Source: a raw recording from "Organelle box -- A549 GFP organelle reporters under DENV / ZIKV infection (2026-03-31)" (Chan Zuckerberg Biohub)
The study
Live A549 human lung adenocarcinoma cells, each well carrying one GFP-tagged organelle marker (six markers in all), were imaged in 3D every 6 hours on a spinning-disk confocal, either uninfected (two wells) or after addition of Dengue or Zika virus. The collection follows organelles and label-free cell structure over time under these conditions.

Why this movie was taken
It is one of nine fields from the Dengue well (C5) filmed with GFP-tagged CLTA, a marker for clathrin-coated vesicles. It was not chosen for what it shows and may be uneventful. Left panel: GFP-CLTA, a maximum projection that may not span the cells' whole depth, shown with gamma 0.7; the brightest parts can saturate. Right panel: label-free phase of the same field, one plane. Scale 0.352 µm per pixel. There are only four frames, at 0, 6, 12 and 18 h after the first; filming began a few hours after virus was added, dose not given. No channel reports which cells are infected. Cells can move, divide or detach unseen between frames. Bleaching, drift and focus are uncorrected. Fields of one well may overlap and are not independent replicates.

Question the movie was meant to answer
In a well given Dengue virus, do the distribution and brightness of GFP-CLTA, and the cells' number, shape and arrangement, change over 18 h, and if so how, compared with uninfected wells?

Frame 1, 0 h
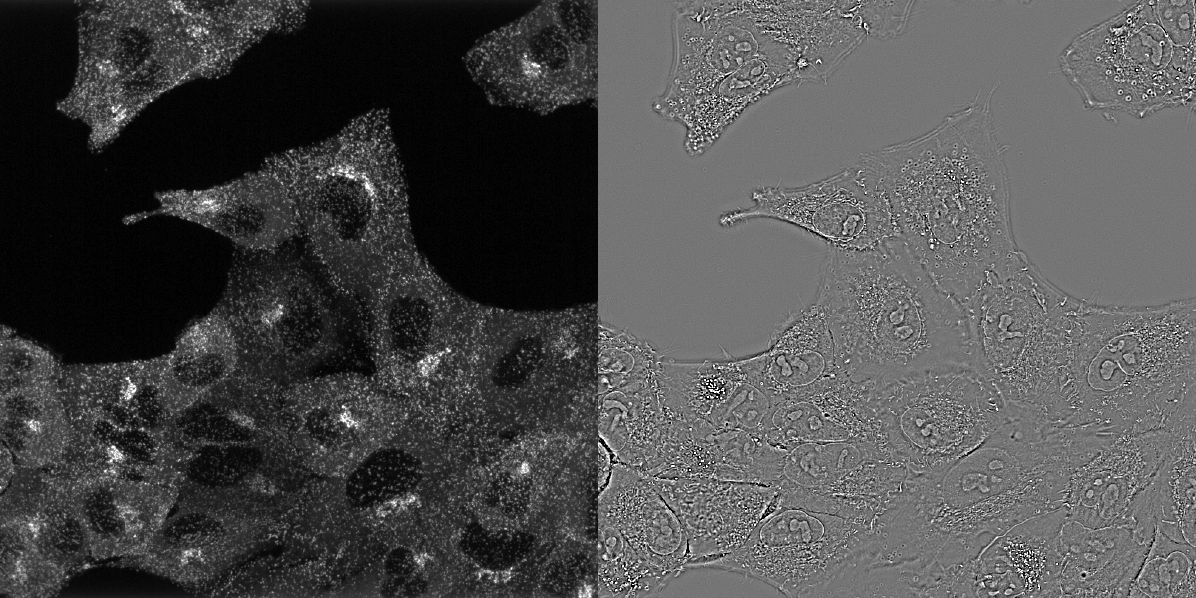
These A549 cells are running clathrin traffic at two main sites. Clathrin light chain A is part of the triskelions that assemble into coats, which bud cargo inward from the plasma membrane and also from the trans-Golgi network and endosomes. GFP-CLTA shows both: fine puncta scattered across each cell, probably mostly coated pits and vesicles, and a dense cluster beside many nuclei, probably trans-Golgi and recycling endosomes. The haze between puncta fits unassembled cytosolic clathrin. Nuclei exclude it, and the dots over them probably sit on membrane above or below, merged by the projection. Haze and cluster brightness differ between neighbours, so expression probably varies.

In other work, dengue virions often enter by clathrin-mediated endocytosis, replicate on ER membranes and leave through the Golgi. Filming began hours after virus addition, so much of the first entry has probably passed; later changes would more likely reflect replication, egress or stress, and nothing here identifies infected cells.

For now the cells look healthy: flat and spread, with intact nuclei and clear nucleoli, some packed with perinuclear granules. They form a nearly continuous sheet with smooth, concave free edges that suggest tension. One edge cell extends a thin process into open space, where separate cells leave room to spread. I see no clear mitotic rounding or blebbing.

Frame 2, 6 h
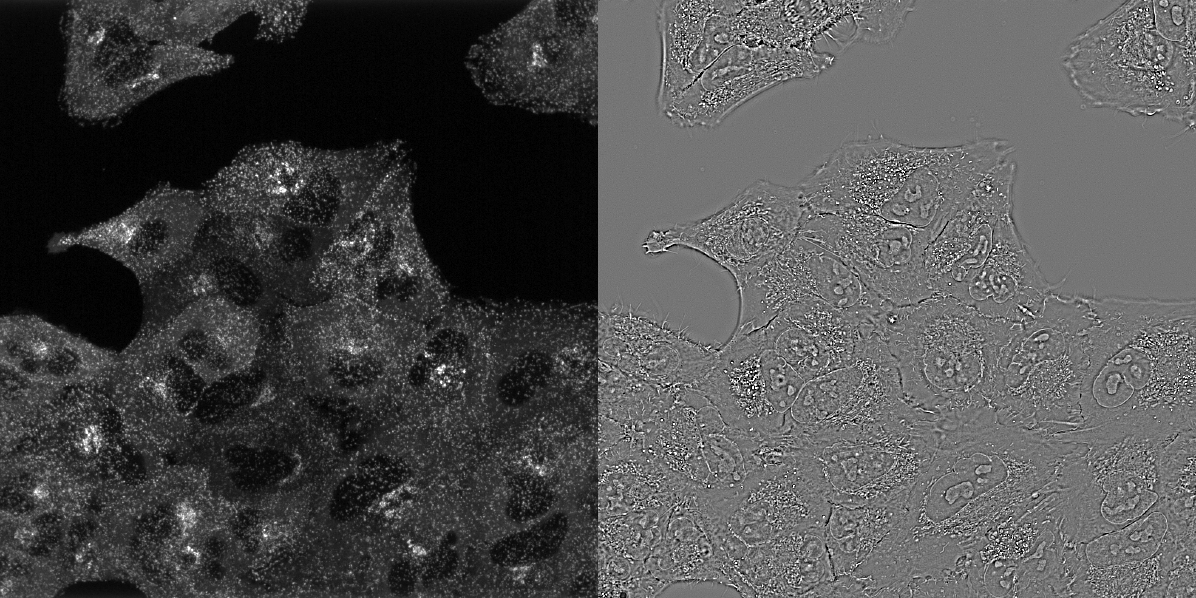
These cells are spreading and migrating into open space while clathrin traffic continues largely unchanged. The edge cell with the thin process has travelled in the direction that process pointed, its nucleus moving about 33 µm, nearly two nuclear lengths, so the process was probably a leading protrusion rather than a trailing tail. Its tip is now broader, with faint GFP-CLTA haze and few puncta, as a thin actin-driven lamella might look, and its clathrin cluster still lies between nucleus and tip. Neighbours have followed, and the bay beside it has lost over half its area behind a smooth, concave margin. The nearly stationary cell across the gap argues against stage drift.

The projecting part of the sheet now holds more nuclei. Two adjacent cells share the low GFP haze of the single dim cell seen earlier, so they are probably its daughters, though division went unseen and immigration could contribute.

Puncta and perinuclear clusters persist, some clusters looking looser. Most nuclei and nucleoli appear intact, but the edge cell's large nucleolus is no longer clear and its nucleus looks coarsely textured, which could be early prophase or a focus change. I see no clear dengue-specific effect.

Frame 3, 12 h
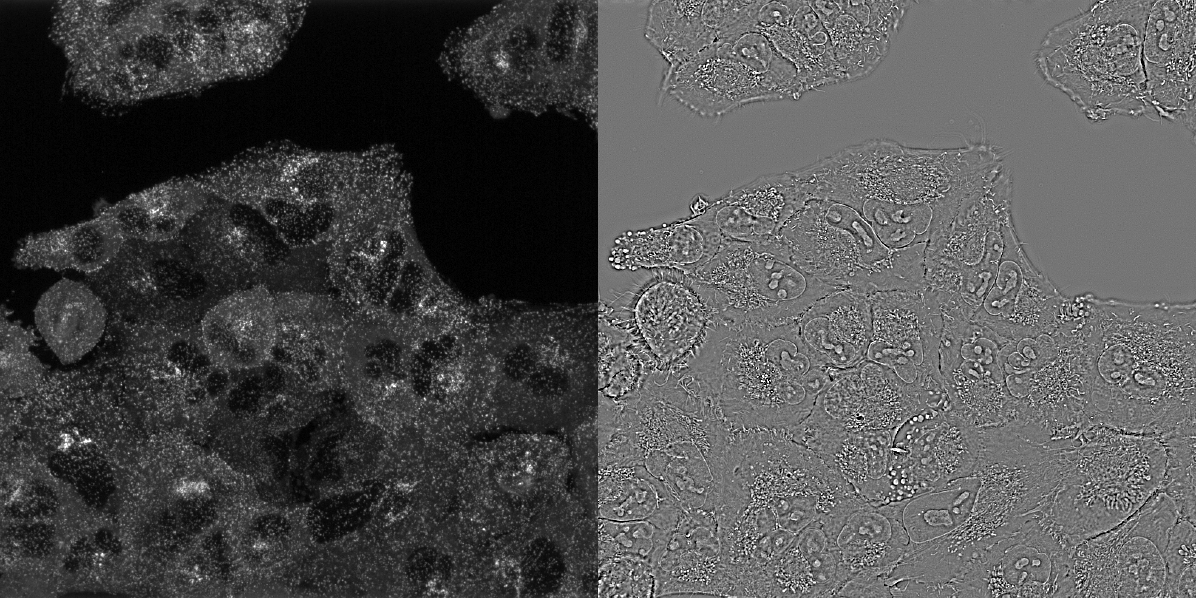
Cells are probably dividing as the sheet closes the bay beside the edge cell. In the bay one cell has rounded up, with fine fibres around its rim that look like retraction fibres still anchored to the substrate. Its puncta sit in diffuse GFP-CLTA haze, with no ordinary dark nucleus but faint elongated central signal. In other work GFP-tagged CLTA sits on the mitotic spindle and in the cytoplasm, in a complex with TACC3 and ch-TOG [PMC7875487]; spindle labelling would fit but is not resolved here. Rounding from stress remains possible.

The edge cell has probably divided too: two cells with the same GFP haze, brighter than their neighbours', now lie in line where one stood. The front one's nucleus is about 21 µm further out; the rear one's lies near the old position. An unseen arrival could also explain the second cell. The front is broad and studded with bleb-like beads.

Rows of similar round bodies mark a cell border deep in the sheet; they could be blebs, vacuoles or debris. Several nuclei in the packed sheet are now deeply lobed. Puncta and perinuclear clusters persist. Uninfected cells filmed alike also round up, show beaded edges and have lobed nuclei by this time, so none of these points to dengue.

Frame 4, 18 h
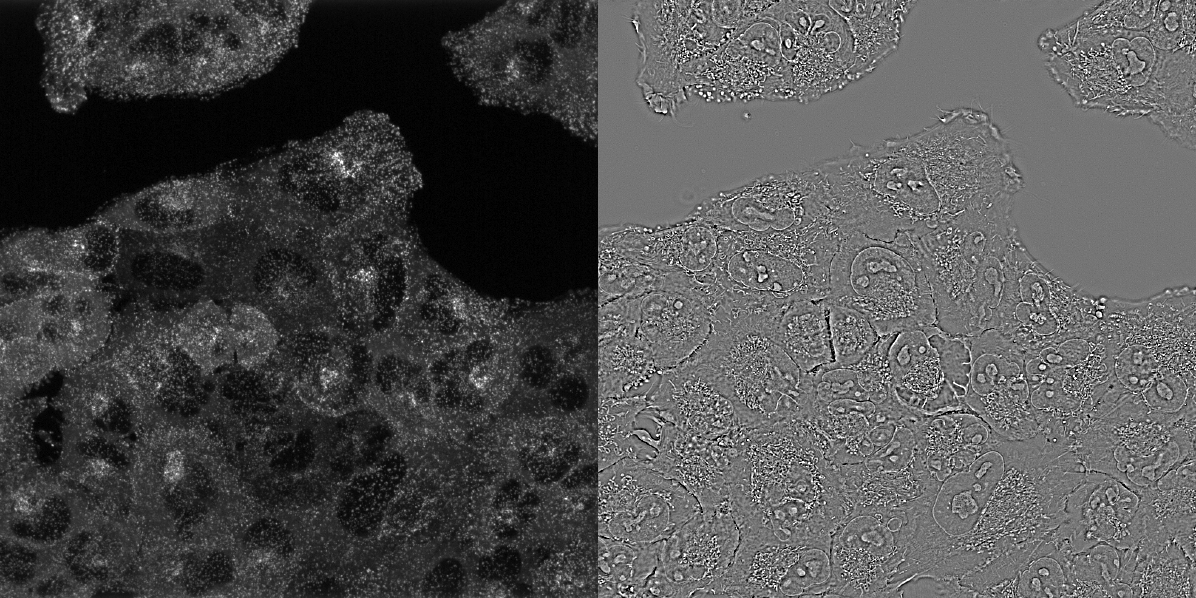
The sheet has closed the bay, and its most active front is now at the opposite corner. The leading edge cell's nucleus has barely moved; its front beads are mostly gone and other cells adjoin its tip, so contact probably halted its advance. At the far corner, a cell has pushed a ruffled lamella rich in GFP-CLTA puncta about 13 µm into open space, its perinuclear cluster facing the front. Bleb-like beads now line the edge of the separate group across the gap.

The rounded cell is no longer visible. Flattened, bright-haze cytoplasm with several small dark areas occupies its place, fitting mitotic exit and respreading, but neighbours may have moved in and daughters cannot be assigned. True gaps with a spiky border, empty of GFP, have opened beside it, suggesting cells pulling apart under tension.

Deeper in the sheet two compact, bright-haze cells meet at a narrow straight cleft, without clear nuclei; they could be the earlier bright pair drawn in, or new daughters of one of them. Clear spaces around another cell still carry GFP haze, so they are probably vacuoles or overlapped clefts rather than open holes.

Many nuclei are now lobed, as in crowded uninfected cells. Puncta and clusters persist and no widespread cell death is evident. Migration, probable division and crowding account for most change.

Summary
These A549 cells maintain clathrin traffic while their sheet migrates, crowds and closes gaps. GFP-CLTA marks scattered puncta, probably coated pits and vesicles, and perinuclear clusters, probably trans-Golgi and recycling endosomes, over a cytosolic haze. At 0 h the sheet has smooth, concave free edges, and one edge cell extends a thin process beside an open bay. By 6 h that cell has travelled about 33 µm in the direction of its process, neighbours have followed, and the bay has lost over half its area; two low-haze cells where one stood suggest an unseen division. By 12 h the edge cell has probably divided, the front cell carries bleb-like beads, and a cell in the bay has rounded up with fibres around its rim and diffuse GFP-CLTA, probably in mitosis. By 18 h the bay has closed, the rounded cell is no longer visible, and a ruffled lamella advances at the opposite corner. Puncta and clusters persist throughout; nuclei become more lobed as cells crowd.

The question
Partly. Cell cover rises from about 65% to 77% of the field, and the projecting sheet becomes more crowded, probably through both division and immigration. The GFP-CLTA distribution changes little: puncta density falls only about 6%. The brightest signal, mainly clusters, falls about 24% (99th percentile within cells). Three uninfected fields, from two wells, behave alike: cover also rises, puncta density falls 4 to 7%, and the brightest signal falls 26 to 29%; two more fields of the Dengue well lose about 30%. The dimming is therefore not specific to the Dengue well; bleaching or crowding could cause it. Mitotic rounding, beaded edges and lobed nuclei also occur in uninfected fields. I find no clear dengue-specific change here, but few wells, unknown infection and only 18 h leave a small or later effect open.

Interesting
1. The clathrin cluster faces the front in the leading edge cell (0, 6 and 12 h) and the ruffled corner cell (18 h). This could mean trans-Golgi and recycling traffic is polarised toward protrusions. Confidence is moderate, from two sites. Co-label Golgi and recycling endosomes, then score orientation in many edge cells at shorter intervals.

2. The rounded cell at 12 h has diffuse GFP-CLTA with faint elongated central signal, which could reflect clathrin on the mitotic spindle, where tagged CLTA is found in other cells [PMC7875487]. Mitosis is probable, spindle binding a guess. Image every few minutes with DNA and tubulin dyes.

3. Round bodies line a border at 12 h; at 18 h one cell is ringed by clear spaces that still carry GFP haze. Clefts between cells already exist at 0 h and in uninfected fields, so they need no viral cause. Honeycomb-like clear spaces appear at 18 h in the two other Dengue-well fields viewed and in none of three uninfected ones; with so few cells this is only a lead, and stress or chance remain possible. Label viral NS3 or envelope protein with a membrane dye, and count such cells blind across all fields.

